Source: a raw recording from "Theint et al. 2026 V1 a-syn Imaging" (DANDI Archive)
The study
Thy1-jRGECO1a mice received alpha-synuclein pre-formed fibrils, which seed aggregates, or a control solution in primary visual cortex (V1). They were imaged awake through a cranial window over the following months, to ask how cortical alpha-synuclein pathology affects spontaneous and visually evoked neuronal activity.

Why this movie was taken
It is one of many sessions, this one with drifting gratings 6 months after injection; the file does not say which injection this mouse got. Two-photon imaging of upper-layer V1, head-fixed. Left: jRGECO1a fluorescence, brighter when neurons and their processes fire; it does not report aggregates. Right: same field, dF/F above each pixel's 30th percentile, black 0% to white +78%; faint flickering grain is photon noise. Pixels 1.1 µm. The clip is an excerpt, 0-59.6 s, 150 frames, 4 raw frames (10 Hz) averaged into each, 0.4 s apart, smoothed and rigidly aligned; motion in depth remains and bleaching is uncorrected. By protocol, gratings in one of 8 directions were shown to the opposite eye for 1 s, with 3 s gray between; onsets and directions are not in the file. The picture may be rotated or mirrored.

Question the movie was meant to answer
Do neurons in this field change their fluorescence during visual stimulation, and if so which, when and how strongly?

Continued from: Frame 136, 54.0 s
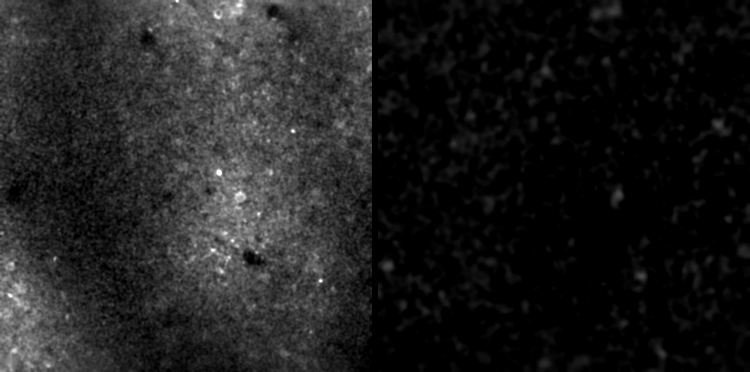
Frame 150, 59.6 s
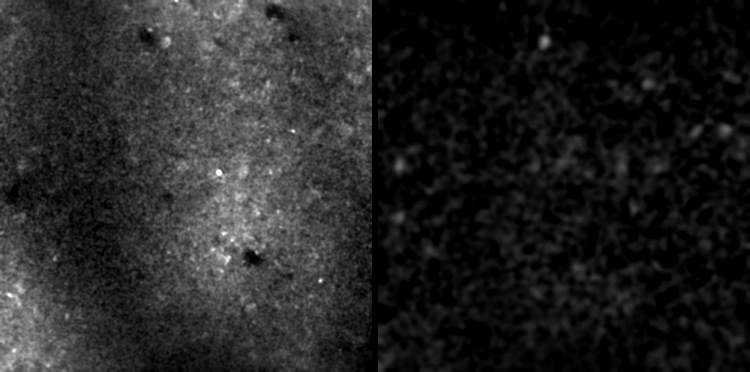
The network moves from a lull to strong, sparse firing, then winds down. A top-edge neuron saturates from 54.4 s, joined at 54.8 s by two cells flanking the lower vessel, one to its left and one below, while the haze stays low; selective spiking fits better than broad input. The top-edge cell stays strong to 56.0 s, probably from repeated firing. A cell right of the brightest compact spot is moderately raised then and still faintly at 56.8 s. At 57.2 s the below-vessel cell returns and fades at 57.6 s as the haze peaks. The haze is deeply low again at 58.4-59.2 s with landmarks unchanged; by 59.6 s only weak signals remain, the clearest beside the upper vessel.

Across the whole minute the haze follows a 4 s cycle, rising about 6% above its mean and then dipping about 5% below it roughly 1 s later. Of 43 active profiles, 13 also keep a preferred time in this cycle, where about two are expected by chance; other periods show no such timing. Stimulus pacing is the likeliest cause. Onset times are missing, so delay and direction tuning remain unknown, and nothing here reports alpha-synuclein.

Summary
In this field of mouse V1, pyramidal neurons turn input and local excitation into brief spike bursts. Calcium entering during spikes brightens jRGECO1a, then clears within a few hundred milliseconds, so each frame mostly shows current firing. Activity was sparse and changed hands. Two neurons surged at 0.8 s, the cell above the lower vessel led at 8.8 s, distant pairs at 11.2 and 18.4 s, and several upper cells at 35.6-37.2 s. The below-vessel neuron fired repeatedly, strongest at 10.8-12.4, 18.4, 30.0-31.6, 38.8-39.6 and 42.4-44.0 s. An upper-right margin cell stayed at the ceiling from 44.4 to 46.4 s.

Beneath these cells, the haze of dendrites and axons swung on a 4 s cycle, with deep lulls near 15, 22.8, 27.2, 34.4, 38.6, 50.8 and 58.8 s. Compact spots kept their contrast in the lulls, so these are probably real drops in neuropil activity, not lost light. Clear tissue movement was limited to about 30.4-31.2, 40.0-40.8 and 45.6-46.4 s.

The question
Neurons do change fluorescence, and the timing points to visual drive, though indirectly. The haze follows the 4 s trial interval: on average it rises about 6% above its mean, then falls to about 5% below it roughly 1 s later. Periods from 2.8 to 5.2 s other than 4.0 s show nothing comparable. Thirteen of 43 active profiles keep a preferred time in the cycle, where about two are expected by chance. The clearest are the cell above the lower vessel, which fires as the haze recovers and is silent about 2 s later, a cell right of that vessel, and an upper-right cell. The below-vessel cell fires mainly during the lulls. In two recordings of this mouse before a black screen the haze had no 4 s rhythm, and only 2 of 61 and 5 of 76 profiles were timed. One of two other mice shown gratings had the haze rhythm.

Strong cells reach the top of the scale (+78%, so true peaks may be higher). Onset and direction are not in the file, so response delay, on- versus off-responses and tuning cannot be read. Stimulus-linked arousal or movement is not excluded. Nothing here shows an alpha-synuclein effect.

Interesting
1. The below-vessel neuron fires mostly while the haze is low, and the cell above the vessel as it recovers. They could be off- or late-responding cells, or cells released from inhibition. Confidence is moderate that both are trial-paced, low about the mechanism. Aligning many trials to onset and direction would test this.

2. Somatic firing and haze partly dissociate: strong cells fire over low haze at 38.8-39.2 and 54.8 s, while the haze peaks with few strong somata at 25.6 and 29.6 s. In other mouse V1 recordings neuropil responses to gratings were more reliable than those of nearby cells (PMC5519560). The haze here may carry shared incoming axons. Confidence is moderate. Axon-specific imaging, with pupil and running records, could separate input from arousal.

3. Each cycle's rise is followed by a fall to below the mean, most often deepest 2.4-2.8 s after multiples of 4 s in this clip. Post-stimulus suppression or inhibition is plausible; withdrawal of gray-screen activity is another option. Confidence is moderate that the drop is neural, low for its cause. Stimulus times, interneuron imaging and a calcium-insensitive label would test it.

